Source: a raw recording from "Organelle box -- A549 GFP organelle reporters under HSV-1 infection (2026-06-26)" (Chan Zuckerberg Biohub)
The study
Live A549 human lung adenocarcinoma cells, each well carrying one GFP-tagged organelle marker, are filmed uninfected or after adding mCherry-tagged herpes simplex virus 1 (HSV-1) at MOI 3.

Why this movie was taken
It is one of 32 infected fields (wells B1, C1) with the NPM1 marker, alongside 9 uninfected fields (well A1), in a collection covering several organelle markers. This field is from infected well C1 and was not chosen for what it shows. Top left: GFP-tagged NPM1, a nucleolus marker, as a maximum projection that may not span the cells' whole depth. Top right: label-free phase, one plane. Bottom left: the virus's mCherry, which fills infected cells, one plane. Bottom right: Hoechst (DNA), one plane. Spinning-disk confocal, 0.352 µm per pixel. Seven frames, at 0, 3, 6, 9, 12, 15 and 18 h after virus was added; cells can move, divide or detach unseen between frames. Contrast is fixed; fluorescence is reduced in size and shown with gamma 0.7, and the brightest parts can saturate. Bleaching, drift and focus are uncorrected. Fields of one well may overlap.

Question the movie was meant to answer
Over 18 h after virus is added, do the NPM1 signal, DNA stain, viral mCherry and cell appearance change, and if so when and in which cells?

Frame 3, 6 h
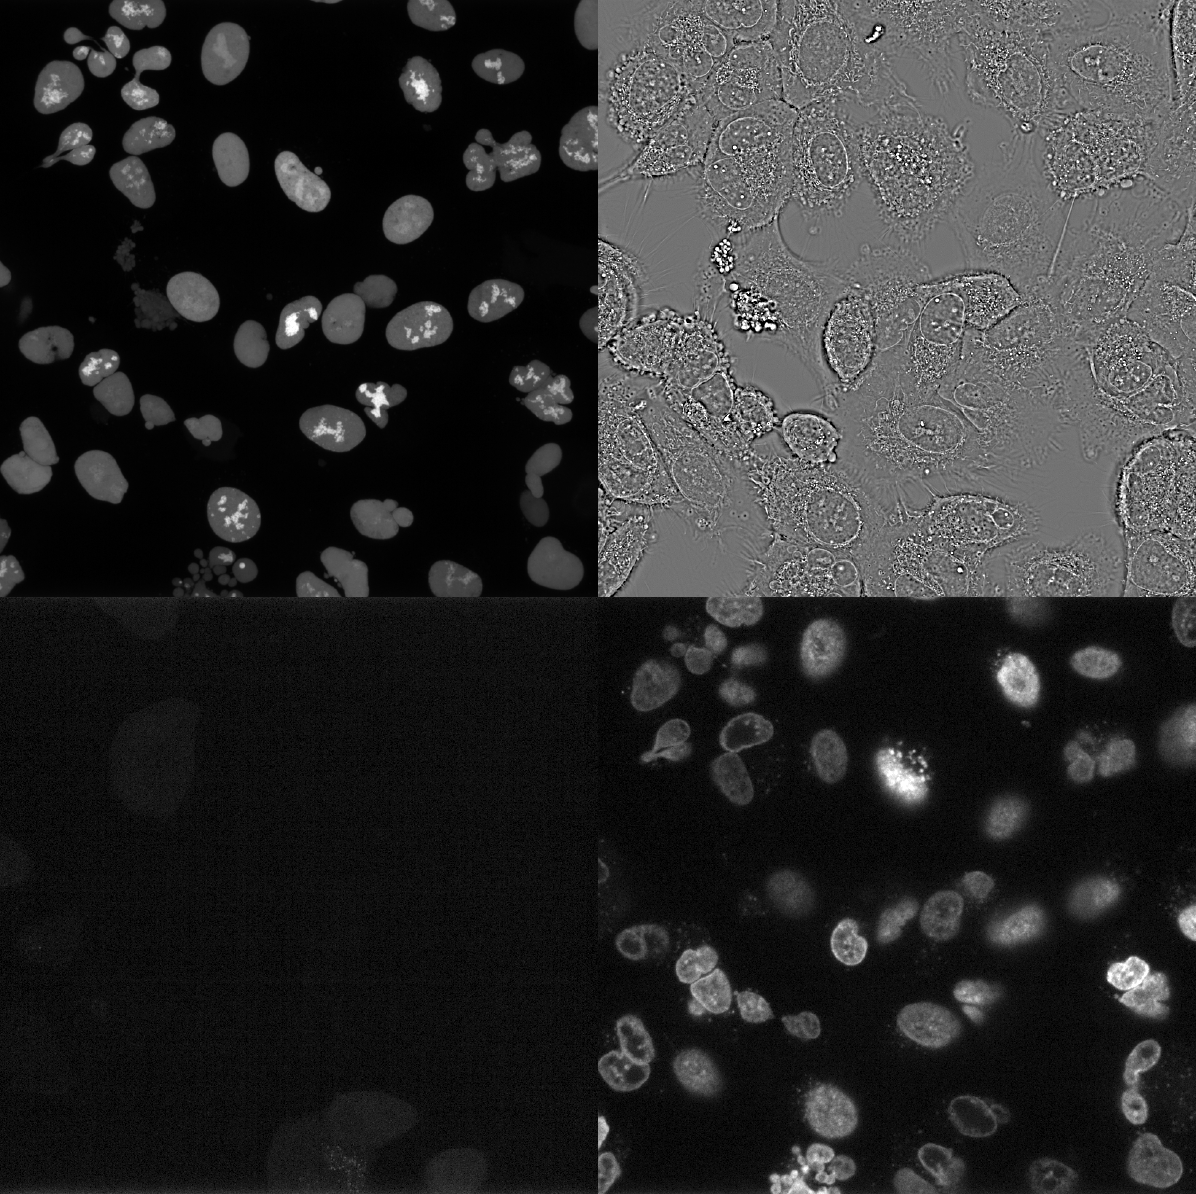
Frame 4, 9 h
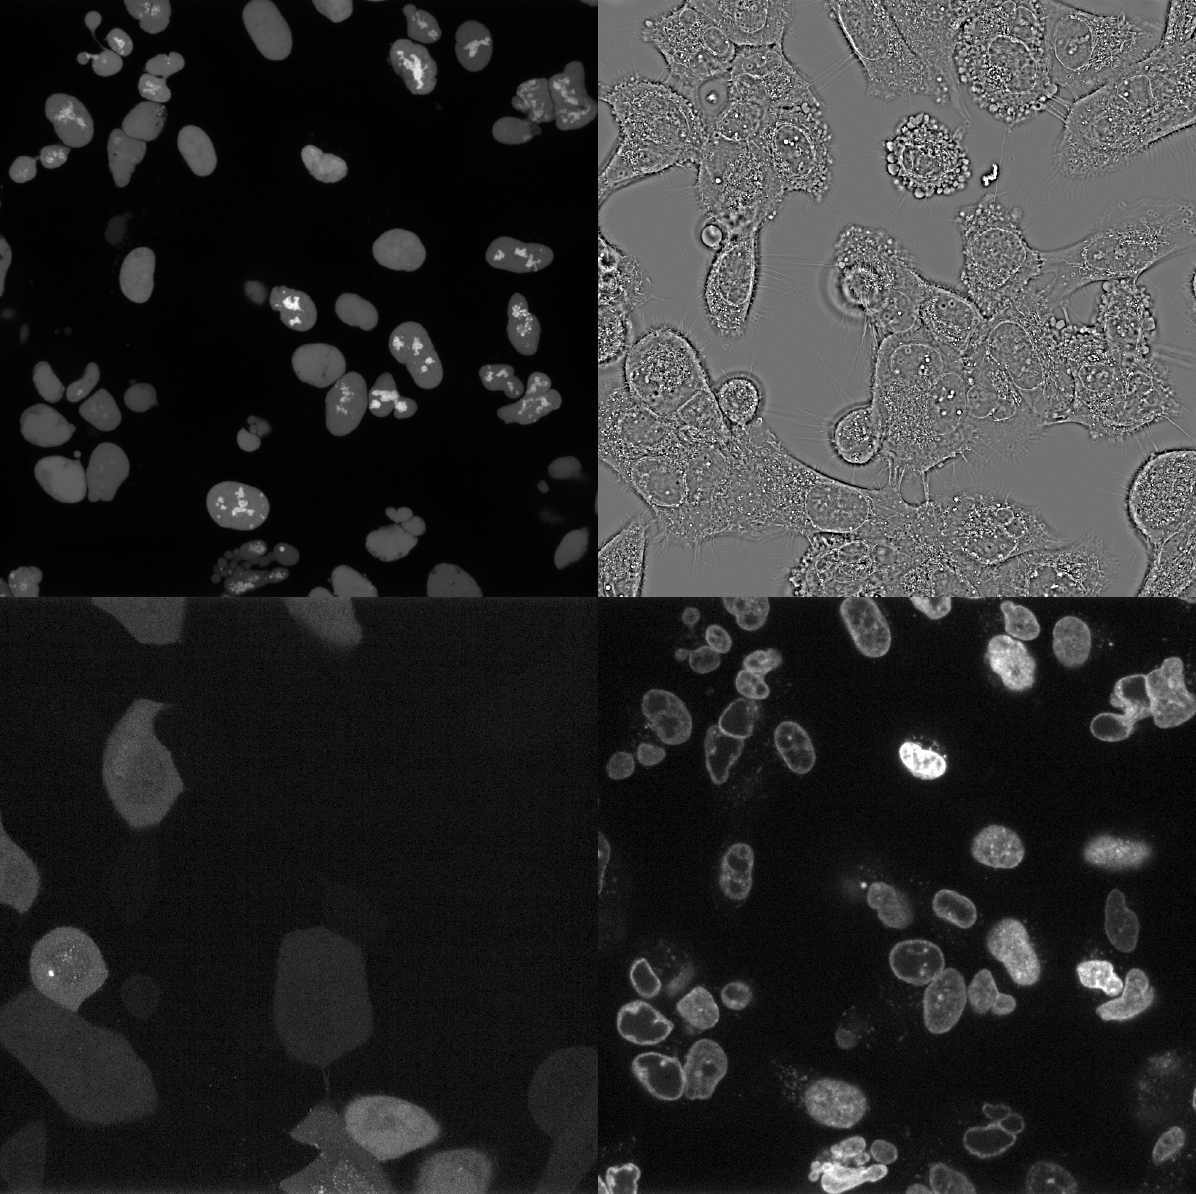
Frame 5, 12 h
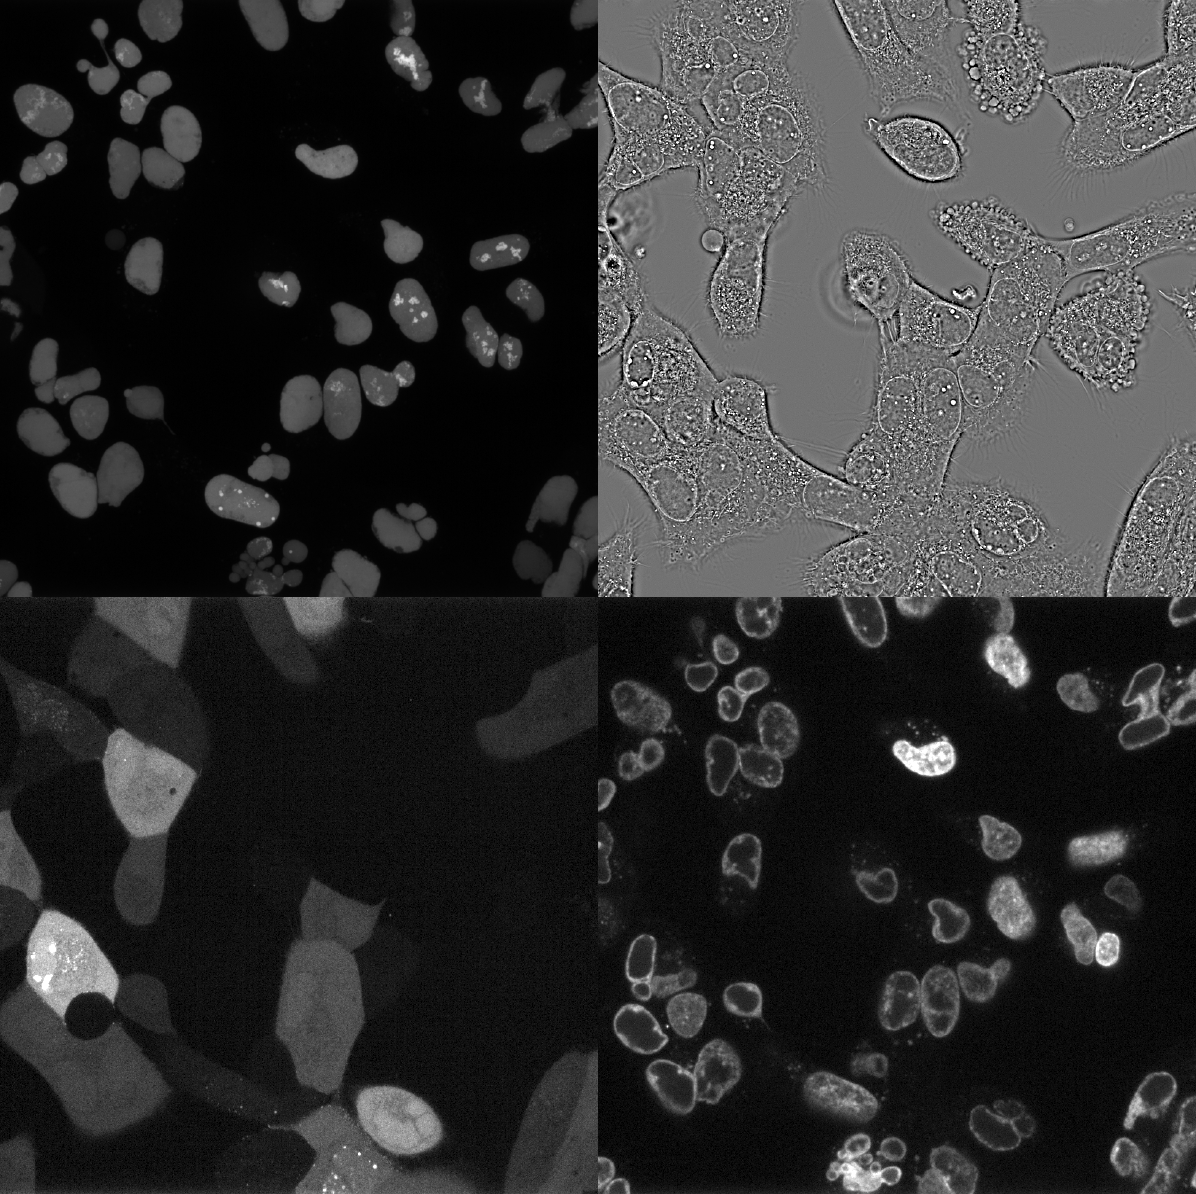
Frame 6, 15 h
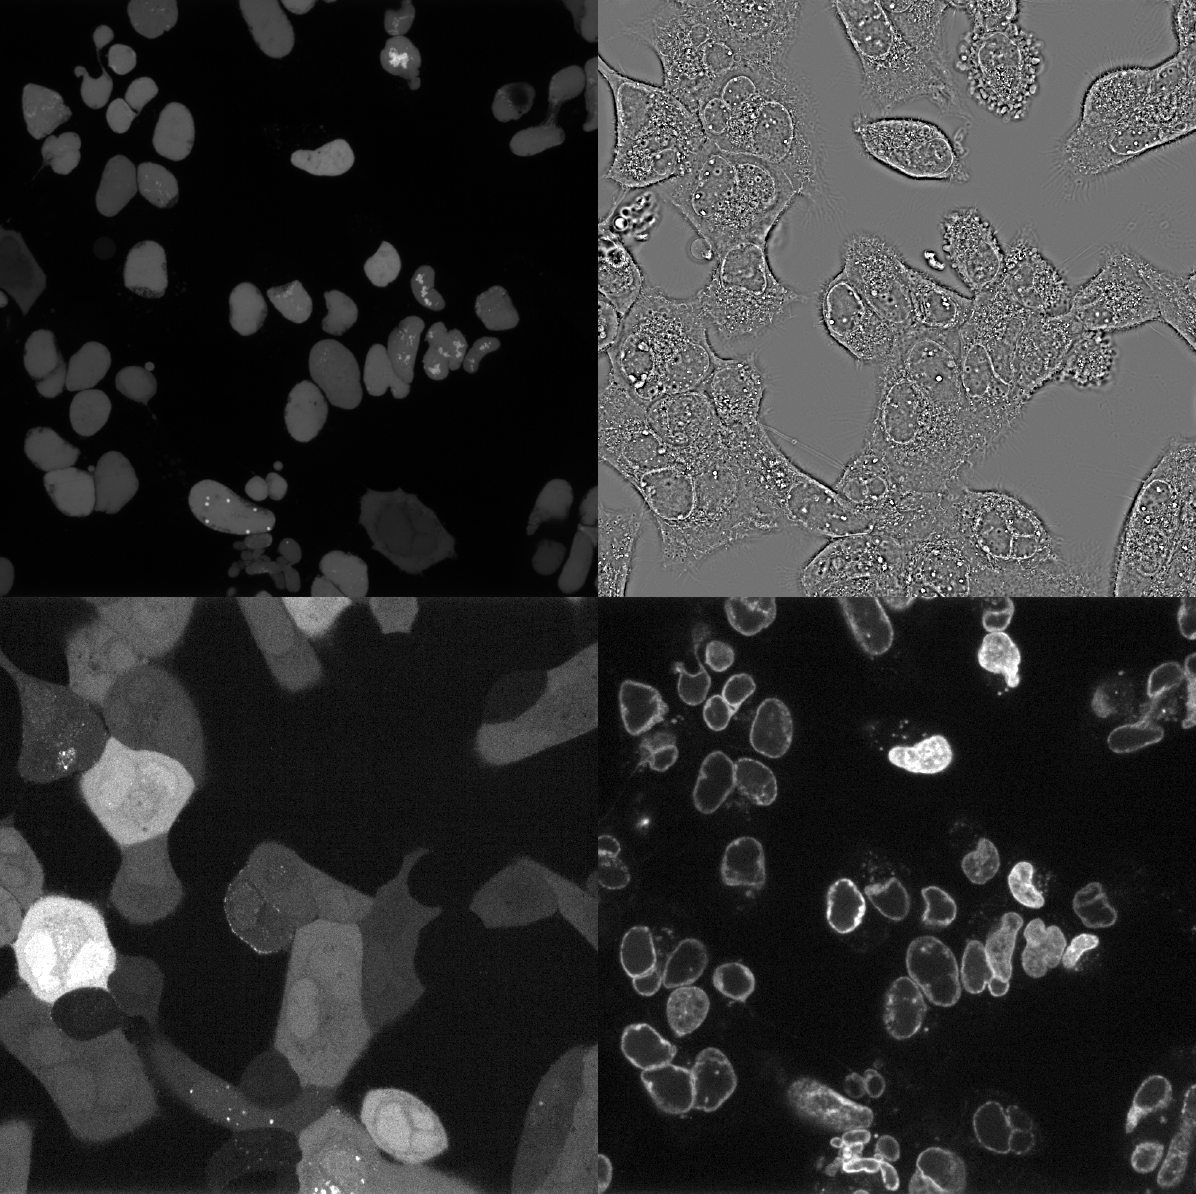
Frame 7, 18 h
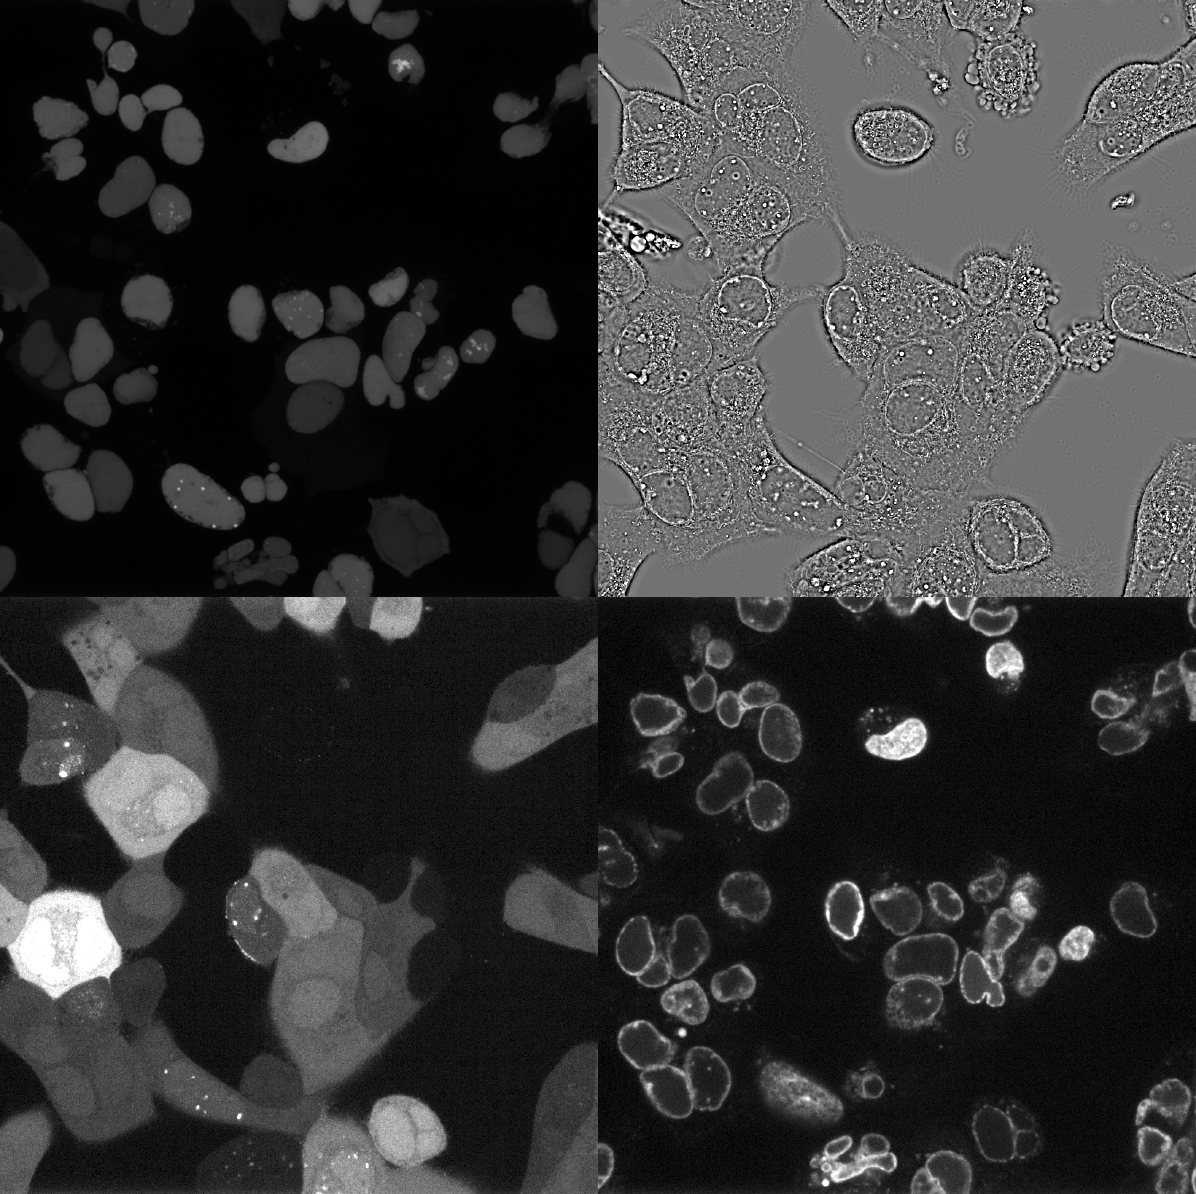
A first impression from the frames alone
Sister nuclei sharing a cytoplasm lose NPM1 one at a time, and the nucleus that remodelled first loses it first. Seen: by 18 h the nucleus that became hollow first has lost more than half its NPM1, with a faint cytoplasmic haze, while its partner stays bright. Where unsaturated, mCherry remains richer in the nucleus that lost NPM1. Inference: NPM1 retention depends on each nucleus's own state, such as local viral genome activity, pore condition or loss of nuclear binding sites, because a purely cytoplasmic switch should act on both. NPM1 re-import from the shared cytoplasm into the intact sister should be traceable and would separate export from failed import. Only two cells show this, and binucleation is judged from phase and mCherry outlines.

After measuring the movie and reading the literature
Fused infected cells can empty one nucleus first
In 3 of 9 herpes-infected cells that held several nuclei, one nucleus lost more than half of its NPM1 within 3 h while its neighbour kept its own, and at least one of these cells had formed by fusion of two cells.

What cannot be tested comes first: there is no membrane or envelope marker, no inert reporter, and no multinucleate control, so the cause is open. What is seen is a difference between nuclei that share one mCherry-filled cytoplasm.

In the brightest mCherry cell, the nucleus whose DNA stain became hollow first falls from 148 to 61 units of NPM1-GFP between 15 and 18 h, while its partner goes from 136 to 158. In a second cell the values are 184 to 81 and 136 to 145. These are the two steepest losses among 33 tracked nuclei (0.43 and 0.45; median 0.90), with unchanged area and sharp Hoechst. Moving or resizing the measuring disc does not remove the drop. So the observation stands for 2 of 2 named cells, as one late step.

Cytoplasmic GFP rises in the same interval and the crude cell totals are nearly kept, 1.03 and 0.93, which favours release over destruction. A partner that goes on holding NPM1 argues against a switch acting on the whole cell. That it recaptures the released protein is clear in one cell only; in the second the ranges overlap, and in B_1_12 the partner only holds. The dim nuclei still exceed the cytoplasm 6- and 11-fold, so leakage, brief rupture and lost binding all remain possible.

The nuclei of the brightest cell are not sisters: at 6 h faint mCherry surrounds only one, and by 9 h a single outline encloses both. Fusion of cells at different stages would explain their being out of step. Nuclear mCherry is richer in the early nucleus before NPM1 falls, and also in early nuclei that keep NPM1, so it does not mark the loss.

Counting all nine multinucleate cells examined in four infected movies, three show an abrupt one-nucleus loss. Evidence against a general rule: in a C_1_6 cell the early nucleus fell least; another C_1_6 cell lost both together; in B_1_6 three nuclei fell together; other bright/dim pairs reflect inherited expression. Controls show no comparable late drop.

The maximum projection cannot by itself dim one nucleus with unchanged outline and add haze, but it, the 8-bit scale and changing nuclear height could produce partner changes of about 10% and limit the budgets. Three-hour gaps hide the order of events.

HSV-1 is known to impair pores and envelope (PMC6584977) and to redistribute B23/NPM1 (PMC3019417). What I did not find in print is a comparison of nuclei within one HSV-1-infected cytoplasm.

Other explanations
1. Two abutting or overlapping cells. About 8%. Against: one mCherry level and outline from 9 h and haze around both nuclei. For: no membrane marker; in B_1_12 a mCherry-negative cell overlies the pair at 12 h and the early/late identity there is not assignable.
2. Dim nucleus out of imaged depth. About 3%. Against: sharp Hoechst rim, unchanged area, simultaneous haze.
3. Inherited expression difference. Rejected for cells 1 and 2 (both nuclei bright until 15 h). Explains look-alikes: the B_1_12 large cell, where the LATE nucleus is dim without a sudden loss (103, 86, 83), the C_1_6 cell at x~320 y~230, and perhaps the B_1_6 pair.
4. Local degradation. About 15%. Against: totals roughly kept, but these are projections.
5. Loss of binding sites or viral activity in one nucleus with an intact barrier. About 25%; consistent with the remaining nuclear excess; not separable here.
6. mCherry richness as sign of NPM1 loss. Not supported: it precedes loss and also marks early nuclei that keep NPM1.

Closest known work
Nearest opened: PMC6584977 (passages read). Wild-type HSV-1 dilates pores and impairs the nuclear envelope in Vero cells (12-16 h), helped by Us3. Same: late nuclear barrier damage. Differs: mainly fixed electron and confocal microscopy; the passages read show no leakage of a host protein and no comparison of nuclei in one cytoplasm.
PMC3019417 (opened): HSV-1 redistributes B23 (NPM1) through UL24. Differs: nucleolar redistribution, not loss of total NPM1 from one nucleus of several.
PMC10535440 (abstract only): a UL24 change gives syncytial plaques; UL24 redistributes B23. 
PMC5923502 (abstract only): NOP53 moves to the cytoplasm in HSV-1 infection. 
PMC13761373 (abstract only): NLS-GFP tracking of single nuclear ruptures, without virus.
Left as new: the difference between nuclei within one HSV-1-infected cytoplasm.

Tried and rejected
Corrected by my own check: small discs suggested that the B_1_12 partner rose from 92 to 126; the 15 h disc sat on the nuclear edge. Segmentation gives 124 to 115 and centred discs 136 to 124, so it held and did not gain.
Also rejected: swelling, depth, saturation and bleaching as causes of the drop; sister nuclei in cell 1; a strict order rule; mCherry as a marker of NPM1 loss. 
Main-movie pair at x~70-115 y~485 excluded: mCherry differs on the two sides (151 and 76), so probably two cells; ratios 0.76 and 0.89. 
The automatic matcher missed the moving B_1_12 pair and flagged edge nuclei, mismatches and, in a control, a mitosis; repeats were chosen by eye, so 3 of 9 is a count of cells examined, not a frequency. 
A C_1_6 syncytium keeps a dim pair (86 to 36) beside a bright nucleus (266 to 197) from 9 to 18 h without an abrupt step; earlier history uncertain.

